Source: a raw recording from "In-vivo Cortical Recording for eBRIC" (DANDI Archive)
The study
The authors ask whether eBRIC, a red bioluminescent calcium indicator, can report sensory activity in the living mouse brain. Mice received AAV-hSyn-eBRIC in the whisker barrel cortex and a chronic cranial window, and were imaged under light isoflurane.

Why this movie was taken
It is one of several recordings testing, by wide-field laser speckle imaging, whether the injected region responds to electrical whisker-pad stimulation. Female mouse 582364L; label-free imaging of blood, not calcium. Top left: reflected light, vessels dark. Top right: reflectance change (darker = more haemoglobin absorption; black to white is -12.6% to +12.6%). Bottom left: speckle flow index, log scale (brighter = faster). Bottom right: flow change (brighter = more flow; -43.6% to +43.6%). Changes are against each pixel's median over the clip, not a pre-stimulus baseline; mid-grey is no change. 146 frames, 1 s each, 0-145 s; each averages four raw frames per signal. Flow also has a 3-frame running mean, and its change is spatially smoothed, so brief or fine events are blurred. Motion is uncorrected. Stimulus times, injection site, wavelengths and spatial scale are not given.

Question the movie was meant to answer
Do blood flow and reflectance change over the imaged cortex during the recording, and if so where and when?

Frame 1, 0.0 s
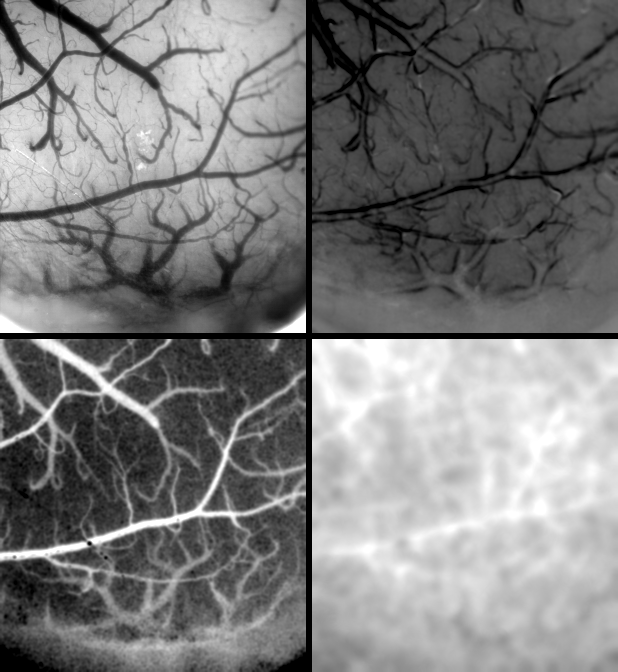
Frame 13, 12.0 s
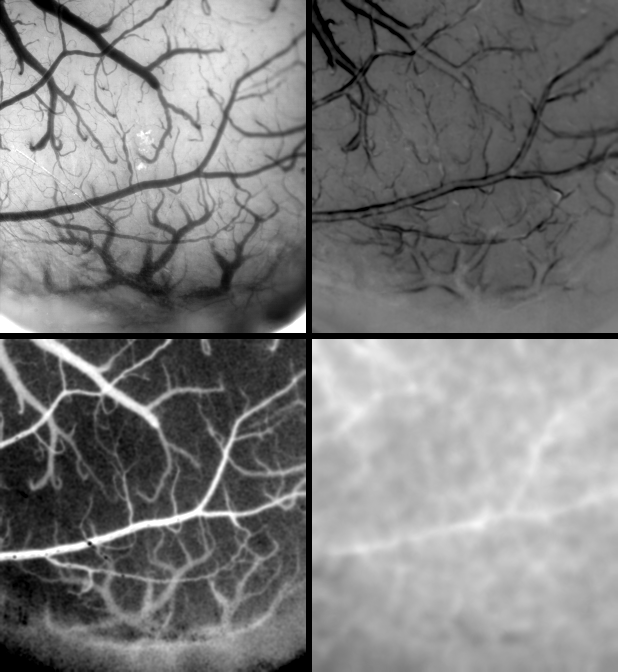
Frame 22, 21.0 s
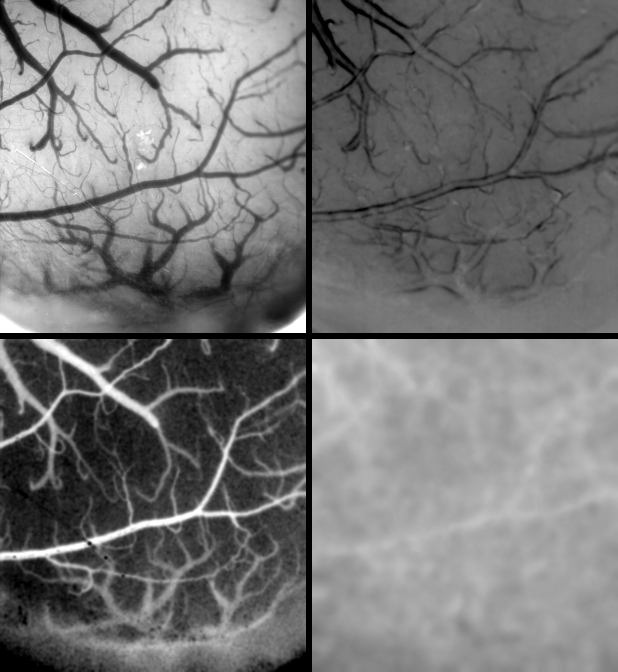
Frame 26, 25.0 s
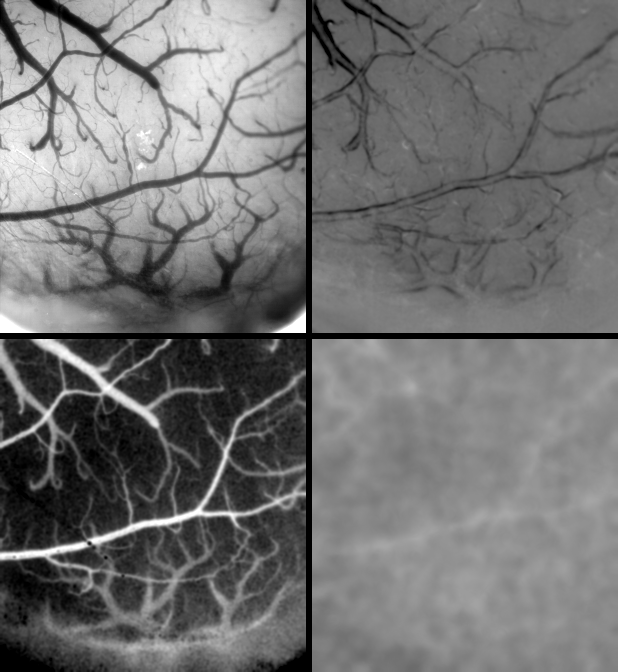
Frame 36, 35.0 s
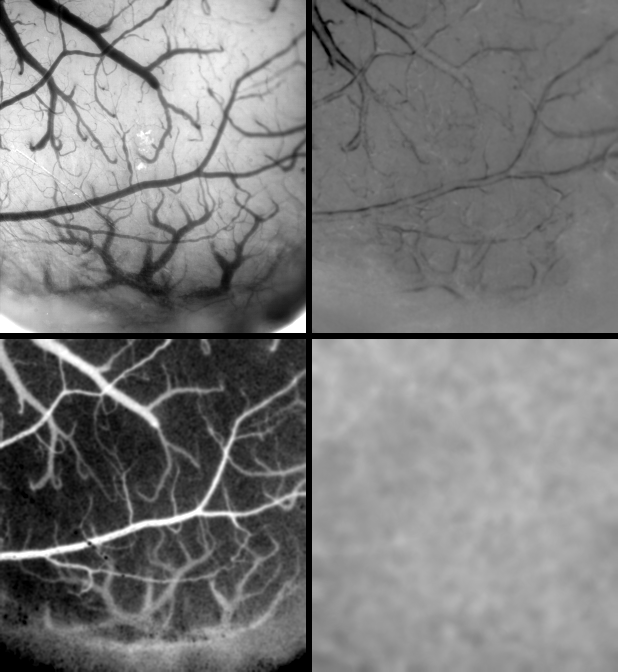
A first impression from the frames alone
Artery width follows the slow decline but not the repeated fast flow surges. Seen: the notes measure near-continuous narrowing from about 15% above to 4% below median width. Over the same period parenchymal flow rises and falls repeatedly (near 6, 14, 35, 43, 84 and 95 s) with no visible widening. In the flow-change map the artery fades into the brightened parenchyma at 33-35 s and reappears as a line at 37-38 s once tissue flow drops. Inference: slow tone may be set in pial vessels and fast flow in smaller arterioles or by pressure. A different reading is that the artery's speckle index is insensitive to fast changes, or that small movements decorrelate speckle more in slow tissue than in a fast vessel. Matched reflectance changes in the larger surges argue against pure motion.

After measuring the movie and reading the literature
Brain surface arteries barely follow fast flow surges
In one anaesthetised mouse, none of 36 multi-second surges in brain blood flow came with even a quarter of the artery widening that the slow trend would predict; the artery moved only by fractions of a percent and usually two to three seconds late, as if it followed flow sluggishly.

The cause of the fast flow surges cannot be tested here: there is no pressure, breathing or stimulus record, and the raw frames are already averaged. What can be tested is whether the visible arteries open with the surges. They do not. Over 146 s the mid-field artery narrows from 13% above to 3% below its median width while flow falls from +34% to -17%, a slow gain of 0.42. Among 36 flow surges in three clips of this mouse, none shows a width gain of even 0.1, one shows a detectable widening, ten a narrowing. Width changes injected into the real frames at gain 0.1 were recovered; at 0.05 they were half lost.

The reader's 'no response' needs amending. A tiny arterial change follows flow by 2-3 s. It peaks at that lag in 14 of 14 measurable artery series, and vanishes when flow is paired with another movie's width. It is weak in the main movie, where only 8 of 16 surges show a late rise and the first half shows almost none. It also shrinks from 0.43 to 0.29 once vessel contrast and tissue reflectance are removed. What follows flow is unlikely to be its cause.

Nor are there clearly two mechanisms. Between the slow trend and the fast surges the gain is intermediate, 0.11-0.16, and a single lagging filter of about 20 s reproduces much of the behaviour in all three clips. That filter was tried after the fact, has a free decay term and overpredicts the fast movement. If it holds, a slow artery is enough, and separate sites for tone and flow need not be invoked.

The reader's own alternatives are partly answered. The artery's speckle signal follows fast change. Frame-scale motion is not correlated with flow, but my stronger motion argument holds in only 7 of 12 artery cases and in 1 of 4 in the third clip. Shake within an exposure stays open. So does breathing aliased by the four-frames-per-second averaging: power near 0.2 Hz appears in every clip. The field-wide pattern (83-94% of fast variance) suits a systemic source but does not prove one.

The passages read in the source paper report none of this. The nearest paper opened, PMC6286957, already shows evoked flow unchanged when pial dilation is halved, yet there pial arteries respond within seconds, against a generally sluggish artery. New here is only the timescale-graded gain in spontaneous flow, in one animal. Full-rate frames with pressure and breathing would decide.

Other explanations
1) Speckle motion artefact (about 12%). Against: correlation of fast flow with image shift 0.08, 0.09, -0.06. My argument that jitter should inflate slow tissue more than fast arteries is only partly met: in unsaturated vessel pixels the artery exceeds tissue in 7 of 12 artery-by-movie cases (4 arteries x 3), and in the third movie in only 1 of 4 (0.88, 1.20, 0.55, 0.38). Sub-exposure jitter is untestable.
2) Artery speckle index insensitive: contradicted in main and other2 at the artery centre (slope 1.00 in both, r 0.97 and 0.98; 0.79 in the third), although 5 px smoothing mixes in tissue. The mid-artery reading in the speckle panel is 41% saturated in main; its few unsaturated edge pixels (7 of 192) give 0.73.
3) Blunt width measure: contradicted at gain 0.1; three thresholds and an optical-density width agree in the artery.
4) Averaging or excerpting: four raw frames per second could alias breathing or heartbeat into several-second beats; reflectance has power near 0.2 Hz in all three clips and only 6-12% above 0.25 Hz. Not excluded, about 15%. The 3-frame mean on flow alone does not make the result. 8-bit rounding limits gains below 0.05.
5) Optical coupling of width to tissue darkening: partly; peak falls from 0.43 to 0.29.
6) Stimulus-evoked flow: unlike a focal barrel response, but untestable.
7) Veins widening in phase (r 0.53): not robust, sign reverses with optical-density width in main. Not claimed.
8) Some small vessels do show positive lag-0 correlation (right small branch 0.28 in main; 'mid' vessel 0.52 in the third). Type uncertain, tracking poor.

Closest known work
Nearest opened: PMC6286957 (passages). Isoflurane rat, forepaw stimulation: pial arteries dilate 7%, penetrating 5%, speckle flow rises 24%; carbenoxolone cuts pial dilation to 3.2% with flow unaffected. Same: flow not tied to pial calibre. Differs: drug and focal evoked response; its pial gain (about 0.29, my arithmetic) resembles our slow gain. It also counts against a general sluggishness, since its pial artery dilates within 1 s and peaks at 3 s. Left as new: a timescale-graded gain in spontaneous, field-wide fluctuations.
PMC6746693 (opened, passages): piglet pial arterioles; velocity and lumen can change independently. Imposed pressure, no fast surges.
PMC6372153 (opened, passages): human near-infrared, pressure oscillations 0.04-0.20 Hz drive blood volume; autoregulation time constant 2.2 s. Same band; no vessels resolved, and much faster than our 18-25 s.
PMC13138759 (opened, passages): model of delayed myogenic feedback giving about 0.1 Hz vasomotion with large diameter swings, unlike here.
PMC6856663 (opened, passages): speckle plus green-light pial diameter at 1 Hz in isoflurane rats; spreading depolarisation and ischaemia only.
PMC7317444 (opened, passages): mouse vessels wide and evoked arterial responses very small under isoflurane.
PMC5622169 (abstract only): speckle flow oscillation bands in rat pial vessels.

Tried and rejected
In-phase venous widening as proof of pressure: sign depends on width measure. Width dip before flow: depends on detrending. Small branches as the fast site: tracking fails across clips (jumps above 100%). Ascending branch in the third movie: width fit failed. 'Slow change larger in artery' (1.24 at centre): the unsaturated mid-artery pixels give 0.43, so not claimed. Uniform slow gain: fails in the third movie for two arteries (right 0.15, left continuation 0.06), where the slow change is small. Single two-timescale split: replaced by a graded gain.

